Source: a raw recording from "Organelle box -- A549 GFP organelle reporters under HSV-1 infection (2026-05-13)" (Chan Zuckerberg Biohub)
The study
Live A549 human lung adenocarcinoma cells, each well carrying one of eight GFP-tagged organelle markers, were filmed uninfected or with mCherry-tagged herpes simplex virus 1 at MOI 3. The collection pairs organelle, label-free, nuclear and virus channels through infection.

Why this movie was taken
It is one of 9 uninfected control fields (well D5) for the RAB11A marker, to compare with 16 infected fields (well C5). Top left: GFP-RAB11A (recycling endosomes), a maximum projection that may not span the cells' whole depth. The others show one plane each: top right, label-free phase reconstructed from brightfield; bottom left, the virus's mCherry channel, here a no-virus control; bottom right, Hoechst (DNA). Spinning-disk confocal, 0.352 µm per pixel. Only 8 frames, at 0, 3, 6, 9, 12, 15, 18 and 21 h after virus was added to the infected wells; cells can move, divide or detach unseen between frames. Contrast is fixed, with gamma 0.7; the brightest parts can saturate. Bleaching, drift and focus are uncorrected. Fields of one well may overlap and are not independent replicates. The field was not chosen for any event.

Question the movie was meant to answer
Without virus, do RAB11A signal and distribution, cell shape and number, and nuclei change over 21 h, and if so how?

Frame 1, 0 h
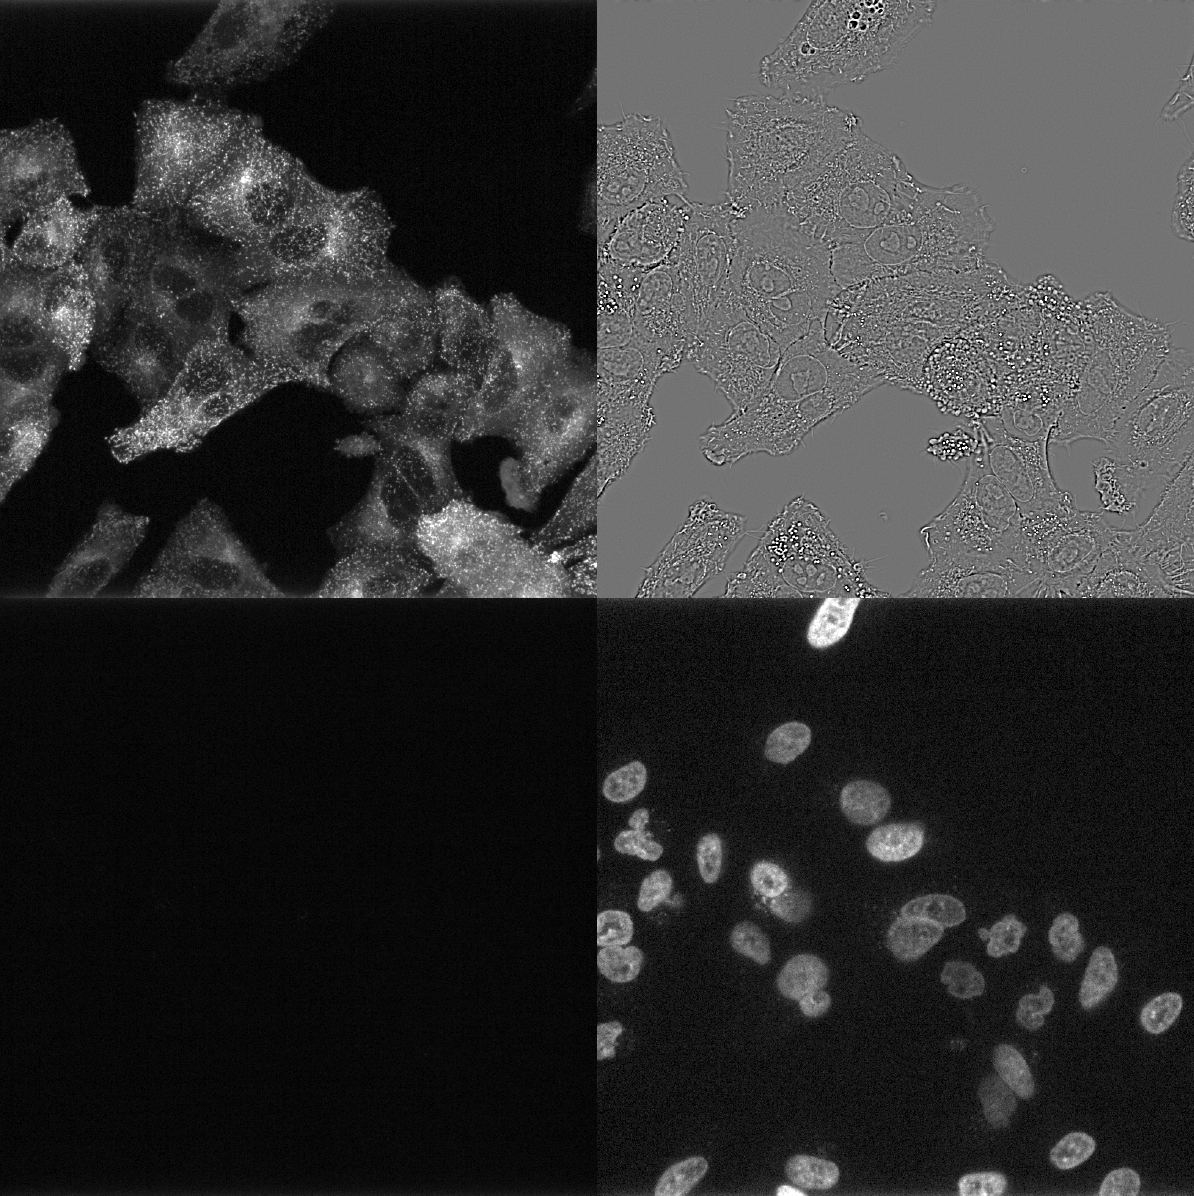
These A549 lung carcinoma cells are running their normal recycling traffic, the baseline against which the infected wells will be compared. RAB11A is a small GTPase that, when GTP-bound, sits on recycling endosomes. From other work, it recruits effectors and motors that carry internalised receptors and adhesion proteins back to the plasma membrane, often through a compartment near the centrosome. Herpesviruses are thought to exploit such post-Golgi and endosomal membranes for envelopment and egress, hence the interest in this marker.

Here GFP-RAB11A marks many small puncta spread through the cytoplasm. Several cells also gather it in a patch beside the nucleus, probably the pericentrosomal recycling compartment, while the hazier signal is probably cytosolic RAB11A plus out-of-focus vesicles. One elongated cell bordering a gap concentrates puncta toward its protruding end, which could reflect delivery to a motile edge. Signal differs greatly between neighbours, probably reflecting expression level.

The cells form a spread, incomplete sheet with open space to grow or migrate into. Most nuclei are smooth ovals, but several are lobed or accompanied by small DNA bodies, so irregular nuclei exist here without virus. A few compact, granular cells or fragments may be stressed or dying. The mCherry channel is empty, as expected.

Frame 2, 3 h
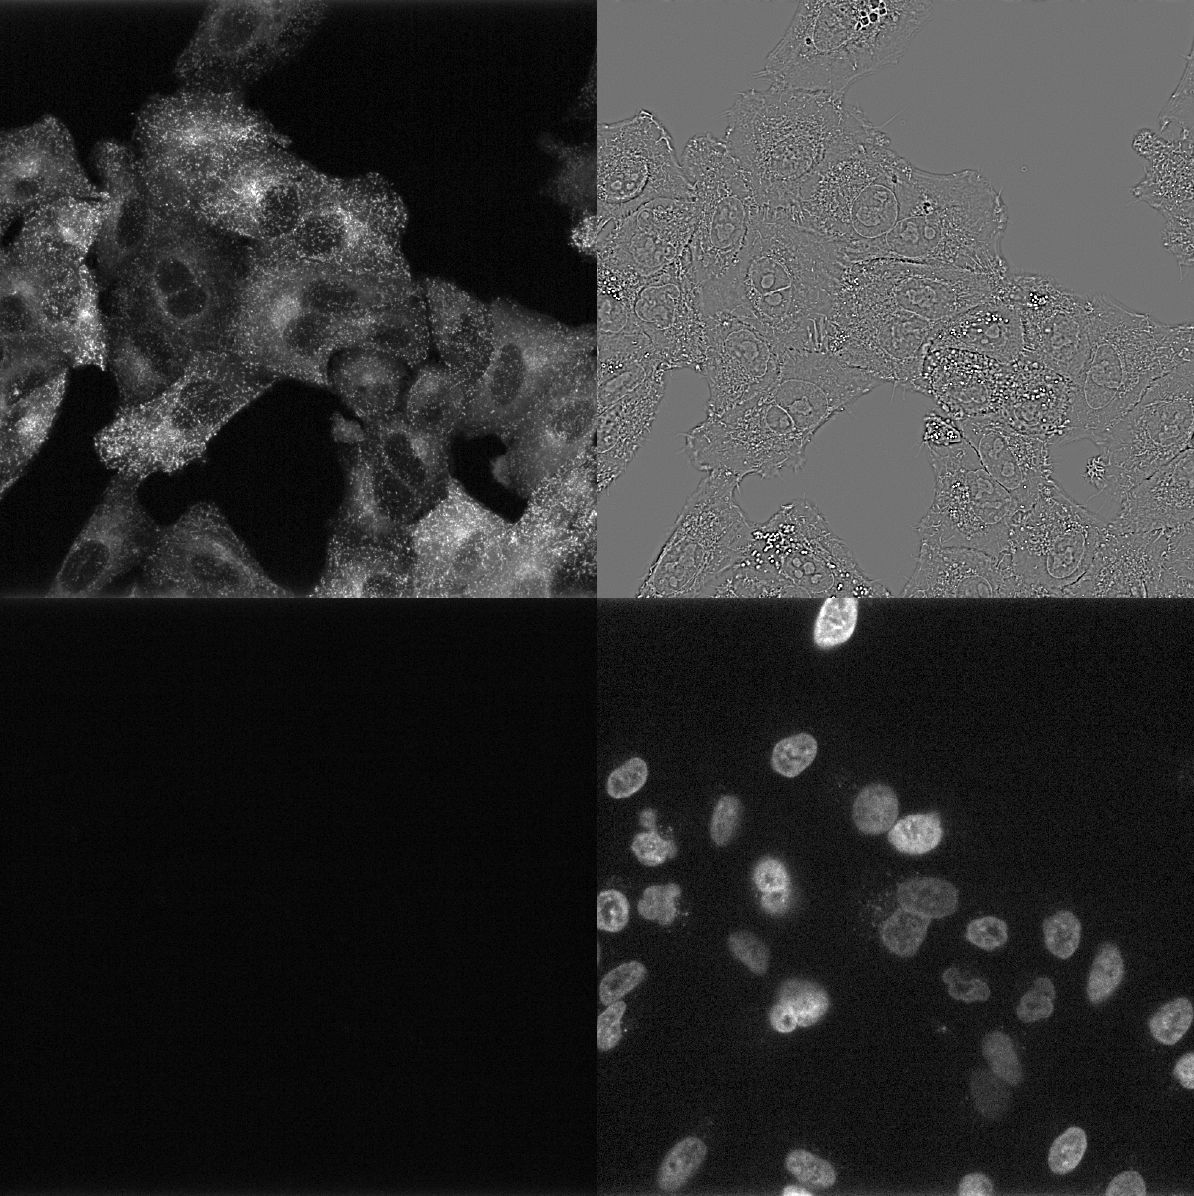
The uninfected sheet is remodelling its edges while its recycling pathway stays broadly the same. The elongated cell at the gap has turned its narrow tip into a broad, blunt front still packed with RAB11A puncta. This strengthens the idea that recycling vesicles gather toward a protruding side, where they could return integrins and membrane, although a thicker front would also look brighter in projection. A neighbour from below has extended to meet it, the slit between cells in the sheet has closed, and the cell at the top has gained contact, so gaps are narrowing by spreading and migration. A ruffled cell, only a sliver at the right border at 0 h, has moved further into view.

Perinuclear RAB11A patches persist in several cells, and one central cell's is more distinct, which could reflect vesicle clustering or focus. No mitotic figure is visible. Lobed nuclei persist, and at least two cells, the central one and a neighbour to its left, hold two closely apposed nuclei, as they did at 0 h, again without virus. The mCherry channel remains empty.

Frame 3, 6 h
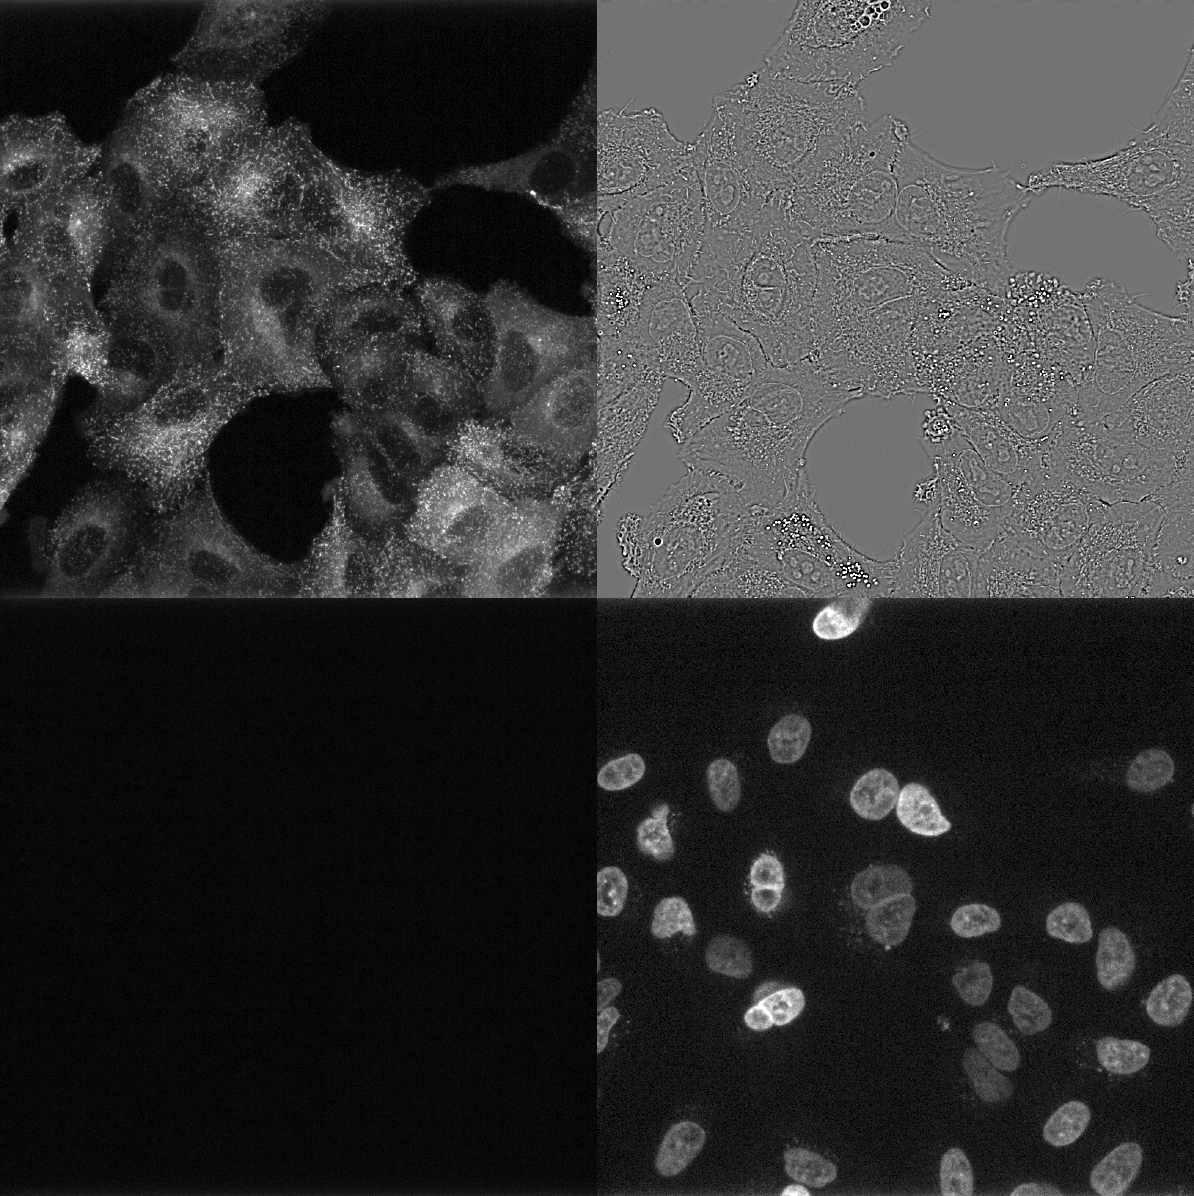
The uninfected cells are still closing gaps by spreading and migrating, now by bridging. The ruffled cell at the right has moved further into view and reaches a tapered process to the sheet, whose edge cell has extended to meet it. A RAB11A-rich cell now fills the small gap at lower right. The larger gap has rounded into smooth concave edges, suggesting contractile actin arcs under tension between contact points.

RAB11A remains punctate. The blunt front described earlier has joined its neighbours, and its puncta now extend through the cell body. This fits front-directed recycling easing after contact, though flattening would also dim the projection there. The edge cell forming the bridge has a strong juxtanuclear cluster with puncta radiating outward.

Two compact, granular cells in the centre have flattened and their lobed nuclei have become smoother, so they were probably compressed rather than dying. Paired nuclei or lobes persist elsewhere. No mitotic figure or mCherry signal is visible.

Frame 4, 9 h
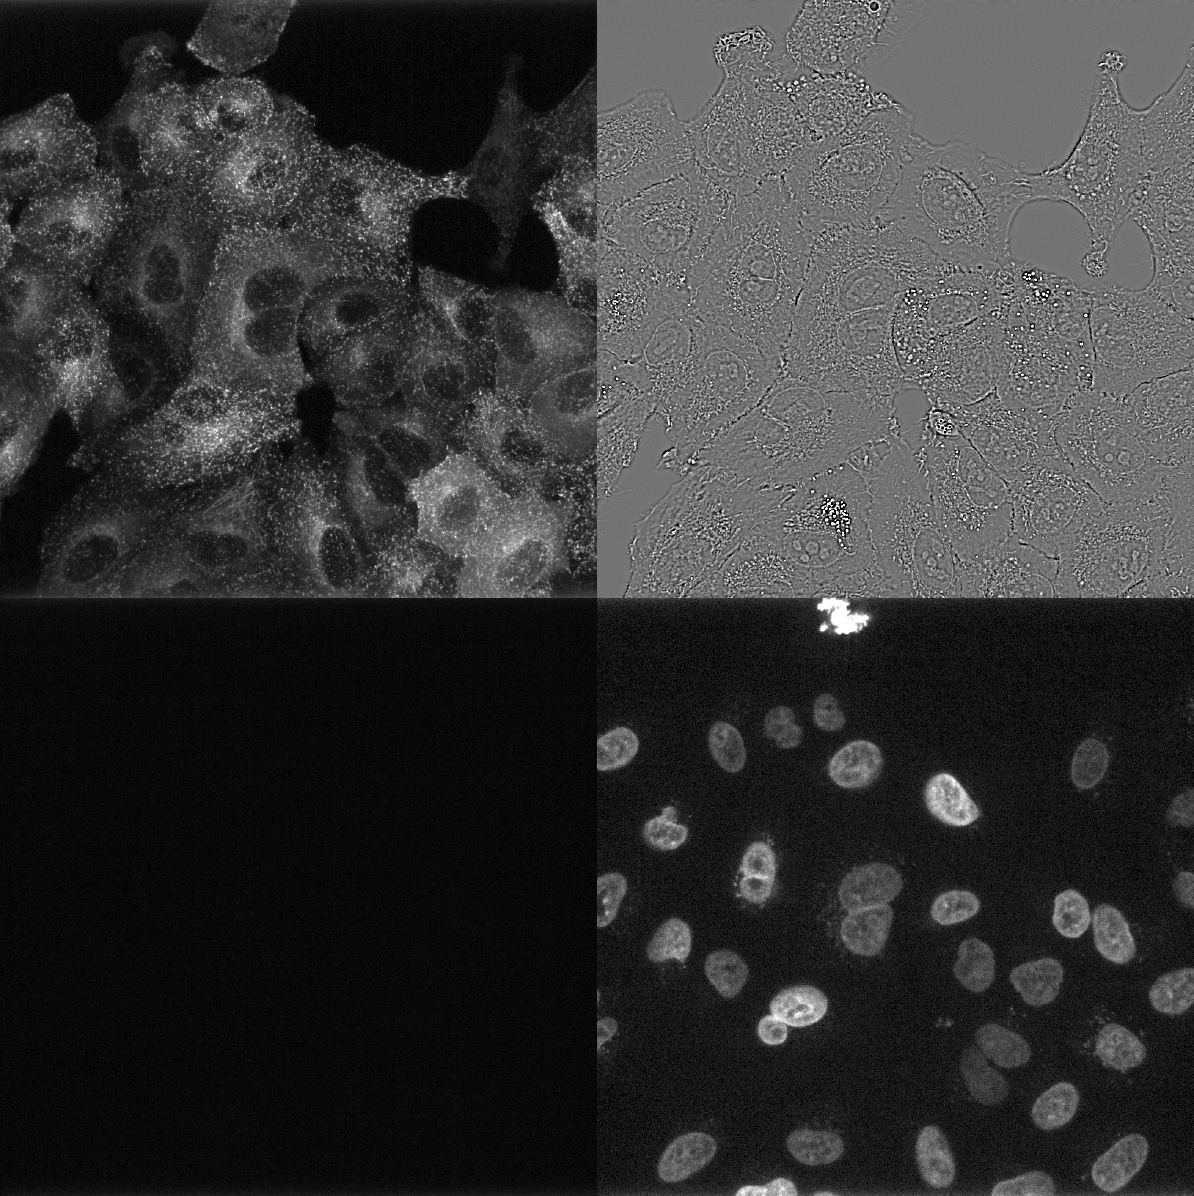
Proliferation is now visible in the uninfected sheet. In the top cell, already the brightest nucleus at 6 h, Hoechst-stained DNA has become ragged, saturated clumps. This is most likely prometaphase chromosomes after envelope breakdown. The cell has pulled back from the sheet and trails fine fibres, but is not fully round; RAB11A appears more diffuse within it. Apoptotic condensation is less likely, since the cell is not blebbing or fragmenting. Just below, two small, dim nuclei in compact granular cells replace one larger nucleus, so that cell probably divided between frames.

Spreading has almost closed the central gap as cells converged from several sides, consistent with the contractile arcs proposed earlier. At the right, a RAB11A-poor cell has become spindle-shaped, with opposite ruffled tips, while the sheet's RAB11A-rich edge cell sends puncta into the thickened bridge. Elsewhere RAB11A remains punctate with juxtanuclear clusters. The central cell is clearly binucleate, and a small DNA body beside another nucleus now stands apart. mCherry remains absent.

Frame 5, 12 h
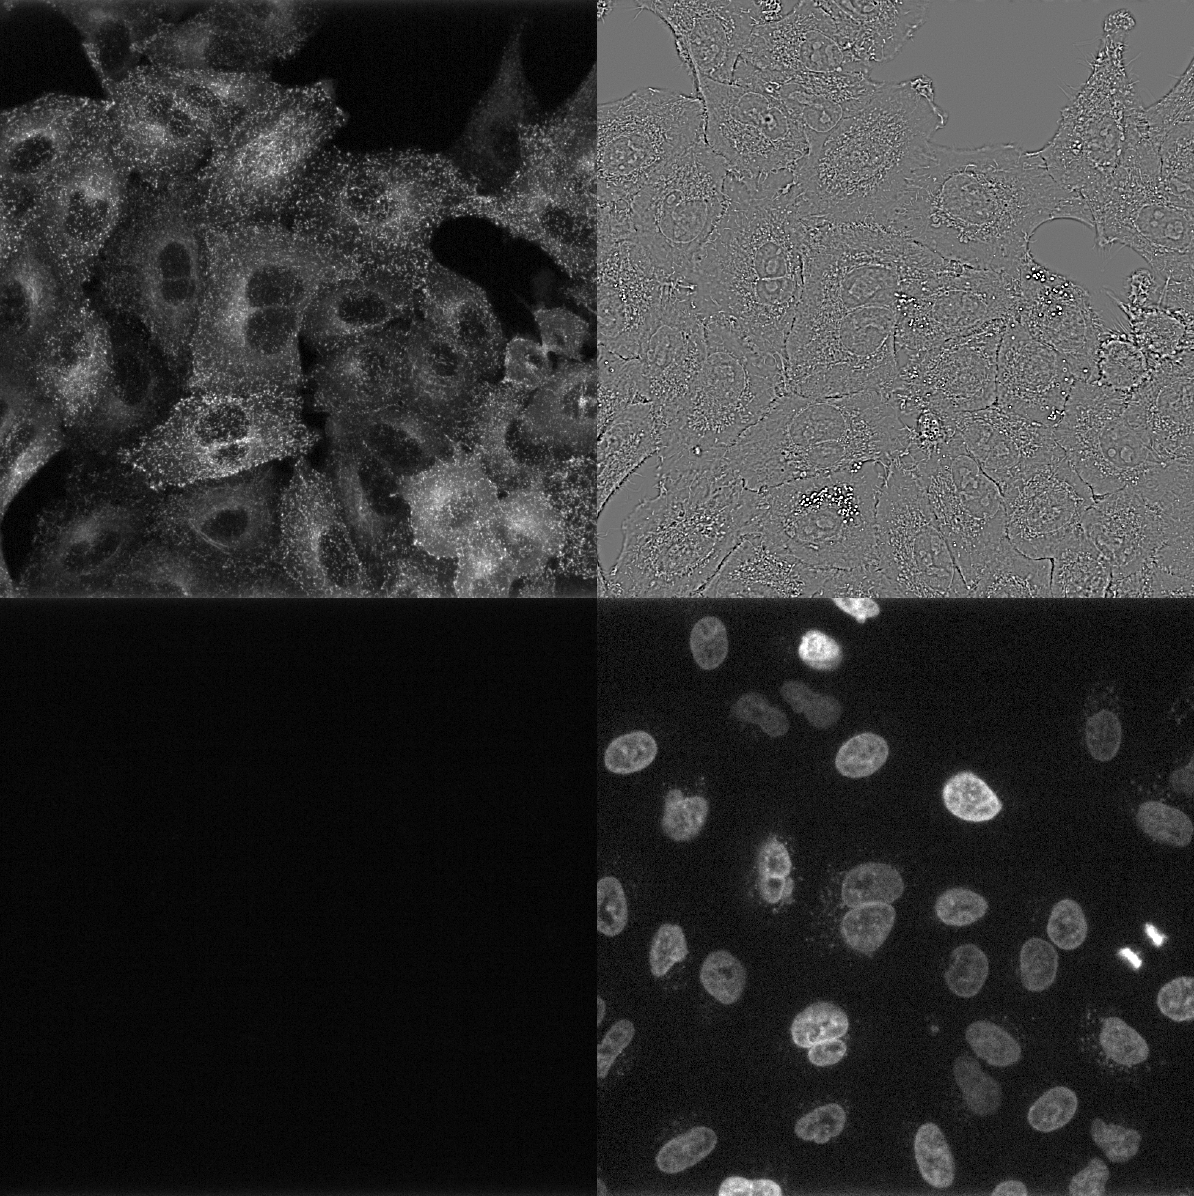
Division now accounts for most of the change in this uninfected sheet. Beside the right-hand gap, one cell has separated its chromosomes into two short, parallel, intensely Hoechst-stained plates, about 11 µm apart, within two small rounded daughters: late anaphase or telophase, with cytokinesis under way. RAB11A outlines these daughters and is about twice as bright where they meet as in their outer cytoplasm. In HeLa cells, a pool of Rab11 endosomes forms beside the cytokinetic bridge before abscission (PMC8933627), so this patch could be membrane delivery to the division site, though overlapping cell edges would also brighten the projection. At the top, two compact, bright nuclei replace the ragged chromosomes and the surrounding cells have flattened onto the sheet, supporting mitosis over apoptosis. At lower right, two small, irregular nuclei replace one, so another division probably went unseen.

The pair of dim nuclei below the top cell has elongated as their cells spread, consistent with postmitotic flattening. The small central gap has narrowed to a slit, and the spindle cell has lost its lower tip and merged its base with the sheet. The satellite DNA body, earlier described as standing apart, now lies against its nucleus. RAB11A remains punctate; mCherry remains absent.

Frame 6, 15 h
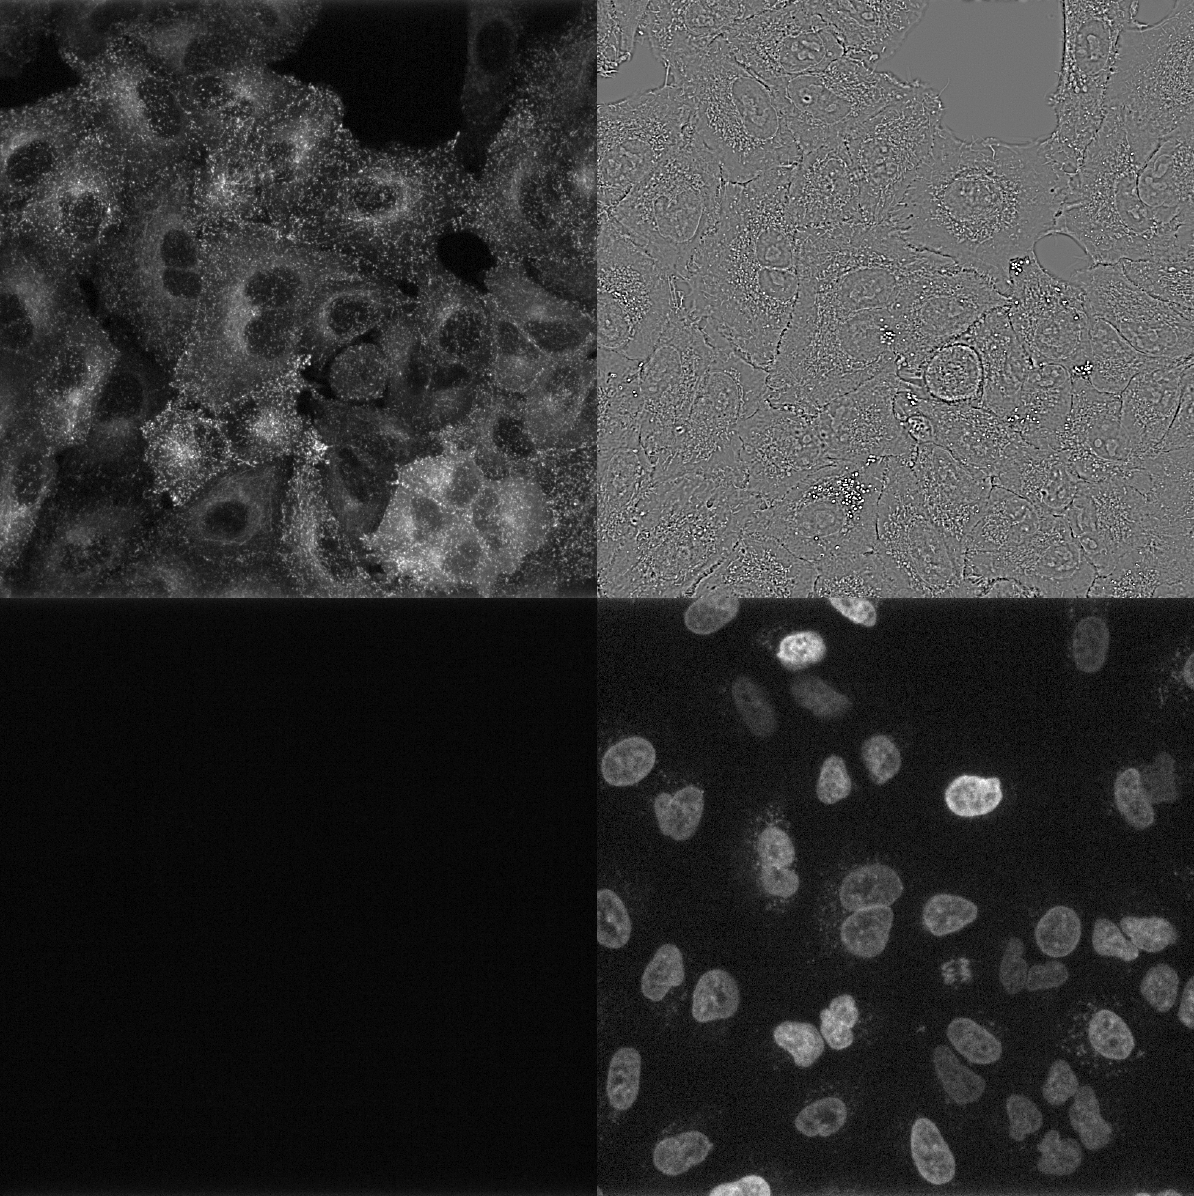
Division has spread through this uninfected sheet. The 12 h anaphase or telophase pair has re-formed two rounder, decondensed nuclei and flattened, so mitosis was completed. In the centre, another cell has rounded with trailing retraction fibres; its condensed chromosomes lie in two parallel, beaded rows about 6 µm apart, probably early anaphase, although a prometaphase ring seen edge-on could look similar. Its RAB11A remains punctate, but the vesicles are scattered evenly, without a juxtanuclear cluster.

Elsewhere, single nuclei have given way to smaller pairs, implying unseen divisions. The RAB11A-rich cell with unequal nuclear lobes has become two compact cells, one with a still-lobed nucleus, so nuclear irregularity did not block division. Each carries a dense RAB11A focus with radiating puncta, probably vesicles gathering along microtubules toward a centrosome after mitosis. The RAB11A-rich patch at lower right now holds four small nuclei, possibly sister cells sharing a high expression level.

Spreading has reduced the right-hand gap to a small oval and closed the lower-left one. The central binucleate cell persists; mCherry remains absent.

